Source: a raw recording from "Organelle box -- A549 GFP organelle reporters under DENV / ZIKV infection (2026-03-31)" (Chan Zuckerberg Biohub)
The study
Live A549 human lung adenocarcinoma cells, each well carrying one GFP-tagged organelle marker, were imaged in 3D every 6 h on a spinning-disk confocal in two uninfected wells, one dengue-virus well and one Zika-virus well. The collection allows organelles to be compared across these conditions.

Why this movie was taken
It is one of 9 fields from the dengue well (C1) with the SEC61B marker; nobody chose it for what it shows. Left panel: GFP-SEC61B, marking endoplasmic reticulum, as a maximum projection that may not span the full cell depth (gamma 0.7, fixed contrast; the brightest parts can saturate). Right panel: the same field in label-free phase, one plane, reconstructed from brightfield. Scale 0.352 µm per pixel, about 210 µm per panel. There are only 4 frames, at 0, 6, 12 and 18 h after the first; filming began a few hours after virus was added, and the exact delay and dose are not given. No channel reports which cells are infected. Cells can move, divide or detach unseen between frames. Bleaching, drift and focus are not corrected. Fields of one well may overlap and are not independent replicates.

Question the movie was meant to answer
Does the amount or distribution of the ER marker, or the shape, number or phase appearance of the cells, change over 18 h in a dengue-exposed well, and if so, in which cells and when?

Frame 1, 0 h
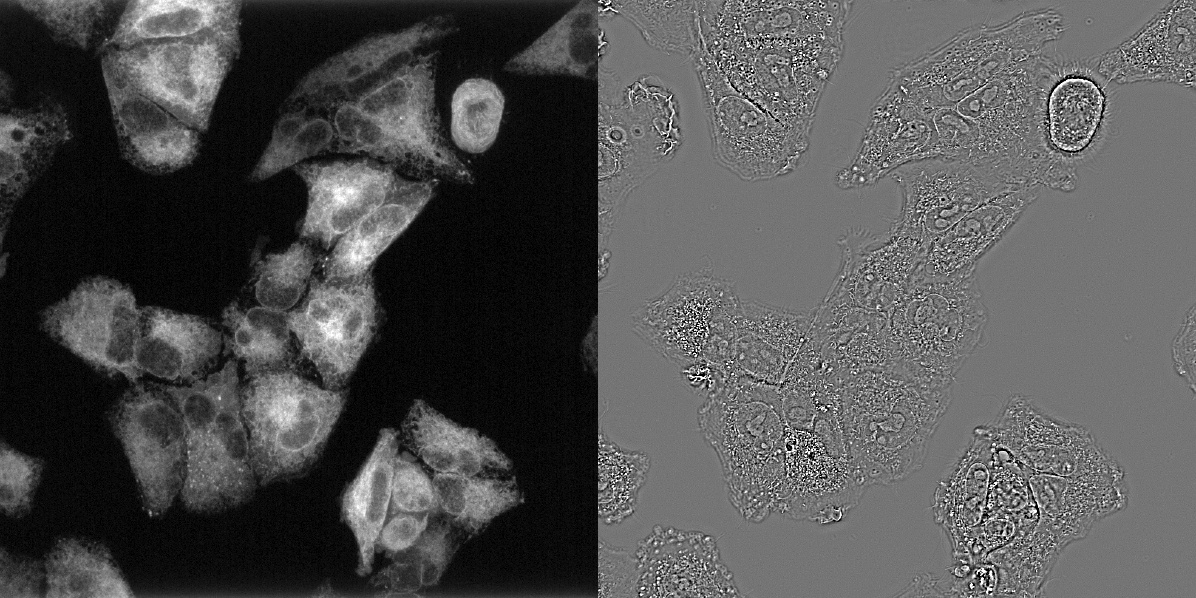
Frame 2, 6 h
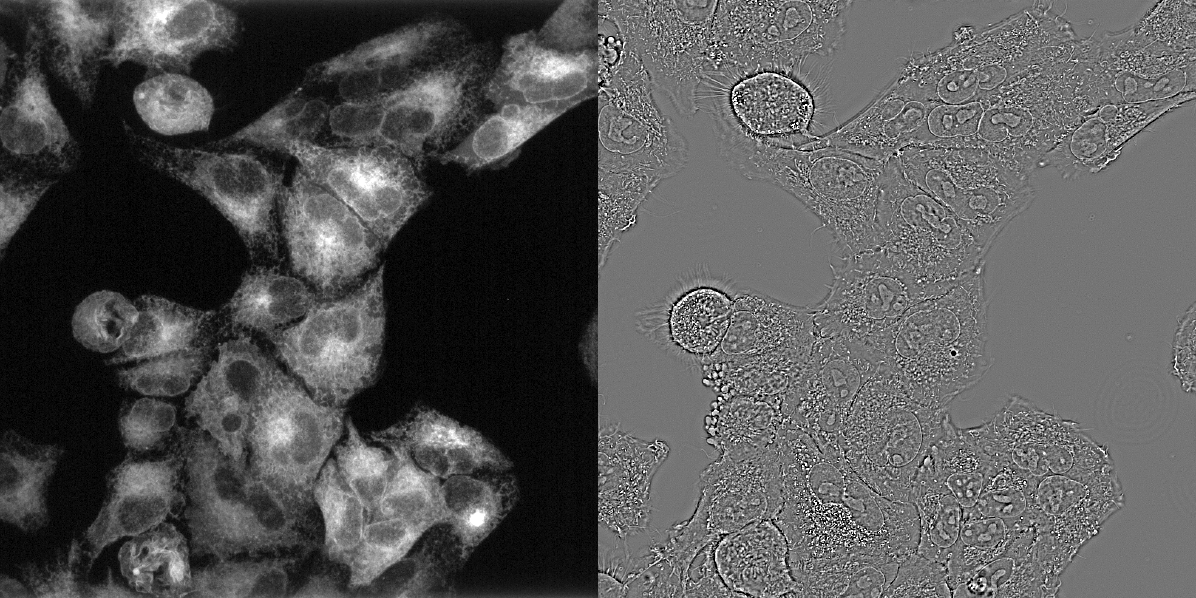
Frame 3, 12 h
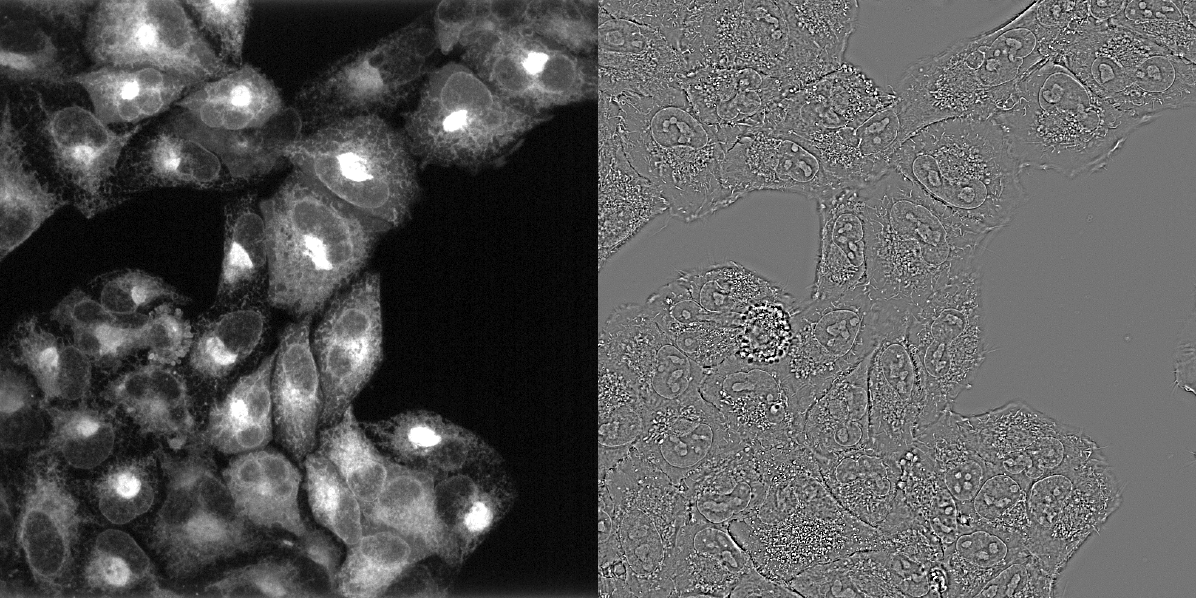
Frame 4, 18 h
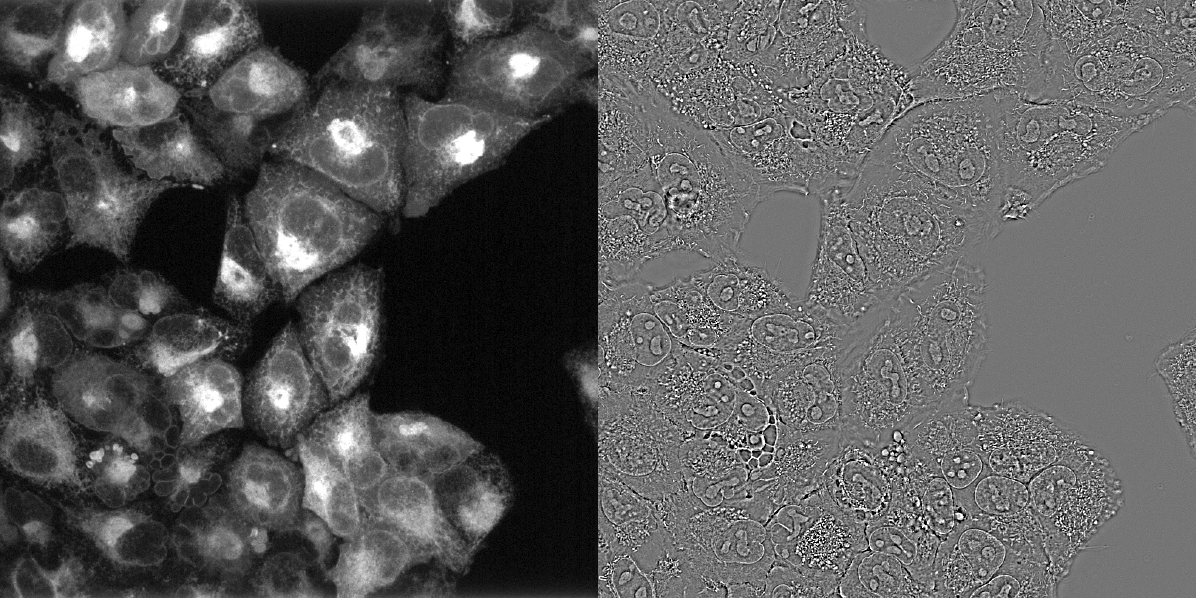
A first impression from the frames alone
Within one 6 h interval, many cells change from a diffuse perinuclear ER gradient to a sharply bounded juxtanuclear SEC61B mass. Frames: at 6 h most cells have radial patches that fade outward. At 12 h many carry a dense mass beside or in a notch of the nucleus, with nuclear rim and peripheral lace still present. The notes report below 2% high-marker area throughout in two uninfected fields and a similar rise in other dengue fields. Established: flaviviruses replicate in ER-derived vesicles that can gather into a perinuclear compartment. Inference: a shared first round of dengue replication gathers existing ER. A well-wide stress effect remains possible because there is one dengue well and no viral label.

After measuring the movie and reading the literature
Dengue-well cells gather ER beside the nucleus
Between 6 and 12 hours of filming, about half of the lung cells in a dengue-virus well (18-19 of about 37) come to carry a bright, sharp-edged clump of endoplasmic reticulum beside the nucleus; none of about 70 uninfected cells do, and it looks like the replication compartment already described for related viruses, although no viral label tests this.

No channel shows virus, there is one dengue well, and no z-stack, inactivated virus or replication inhibitor was available. The cause and content of the structure are therefore untested. What follows separates what is seen from what is inferred.

Seen: at 6 h the endoplasmic reticulum (ER) of most cells forms a halo that fades outward; 1-2 of about 32 cells carry a bounded mass. At 12 h, 18-19 of about 37 cells carry a bright, sharp-edged mass beside or in a notch of the nucleus, with nuclear rim and peripheral network still present. A second dengue field shows about 20 of about 38; two uninfected fields show 0 of about 35 and 0 of about 37. These are single-observer, unblinded counts. About half of the cells, not most, are affected.

A local-contrast detector agrees. Its objects hold 1.2% of the ER signal at 6 h and 11.1% at 12 h in the main field, 10.6% and 13.9% at 12 h in two further fields of the well, and never more than 0.7% in uninfected fields, which grow as crowded or more so. A Zika field rises to 4.9% with rounder masses. The detector also picks up vesicles, debris and rim fragments. Looser settings raise the control figure to 3.1%, and global intensity thresholds separate the conditions poorly. The step is concentrated between 6 and 12 h but DENV_6 starts earlier.

Could the processing cause this? The maximum projection may exaggerate thick regions and the peaks saturate, but uninfected fields had the same processing and show no masses. The same limits mean that total ER marker cannot be measured. The claim that existing ER is gathered is weak: the signal outside masses falls 10-15% in dengue fields, but one uninfected field dims as much over another interval without masses.

The best explanation, about 80%, is the flavivirus main replication compartment. Live imaging has shown Zika, and reportedly dengue, concentrating ER into perinuclear clusters that carry viral proteins from about 16 h after infection (PMC10754076). The same marker forms dsRNA-positive perinuclear crescents in Zika-infected glioma cells (PMC7708840), and perinuclear ER brightens in live dengue-infected cells (PMC9640912). The main rival is an infection-triggered collapse of ER toward the cell centre that is not the replication site.

The finding is real but known. What is left as new is the cell line, marker and virus combination. In two central cells the mass appears where a softer focus stood before; whether ER condenses in place, rather than by merging of scattered clusters, cannot be tested at 6 h spacing. The record has no paper and does not report the change.

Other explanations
1) Infection-triggered ER stress or innate response that collapses ER to the cell centre without being the replication site: about 12%. For: in two cells the site coincides with the 6 h radial focus, and some cells vacuolate or die. Against: peripheral lace and nuclear rim persist. Not separable without viral staining.
2) Inoculum or well-specific effect: about 4%. For: one dengue well, and both affected wells received inoculum while the controls have no stated mock inoculum. Against: similar change in a second virus well, in only about half of the cells.
3) Organized smooth ER (OSER) from the tagged protein as sole cause: about 2%. Against: bright uninfected cells lack masses, and a bright dengue-well cluster lacks them too.
4) Crowding, time or light: about 1%. Against: two uninfected wells.
5) Focus, saturation, projection or display: about 1%. Same processing in all fields. Projection could exaggerate a thick region but would do so in controls.

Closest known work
Nearest: PMC10754076 (opened, passages only), 2023. Same: live ER marker; ER concentrates in dense perinuclear compartments, in >80% of Zika-infected cells by 32 h, rising from 16 h after infection; clusters contain NS proteins; dengue reported to do the same (its Figure S2B-E, not viewable here). Differs: HeLa, RR-mNeonGreen, mainly Zika, super-resolution, with many small clusters that merge and move inward; here A549, SEC61B, dengue, 6 h sampling. Left as new: only the cell line, marker and virus combination in live imaging.
PMC7708840 (opened, passages): Zika in U87 cells with Sec61beta-GFP, fixed at 48 h; dense crescent-shaped perinuclear ER overlapping dsRNA. Same marker and shape class; differs in virus, cell and being fixed.
PMC9640912 (opened, passages): live dengue infection; perinuclear ER intensity rises over 20 h with an infection reporter that starts about 8 h after infection, not in mock. Read there as ER expansion; no bounded mass described in the passages read.
PMC8540793 (abstract only, not opened): dengue replication organelles comprise convoluted membranes and vesicle packets.

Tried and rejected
My first wording, most clearly labelled cells, was withdrawn: the count gives about half. Global intensity thresholds did not separate conditions well except for the very brightest pixels, so a local-contrast detector was used; it marks visible masses but also rim pieces, vesicles and debris. Small peripheral objects: 19 to 21 to 31 in the main field, no fall that would show convergence, and they include rim fragments. A third tracked cell (right edge) had a mass at 6 and 12 h but a soft edge at 18 h (gradient 0.119 to 0.041); its identity is not secure. Half-maximum mass area was not used (saturation). Phase texture is lower inside masses (0.80-0.82 of the surroundings, main 12-18 h; DENV 0.81-0.87) but at 6 h it was 0.90-0.97 and control objects are too few; only a hint. The redistribution claim was weakened after the uninfected2_0 comparison.

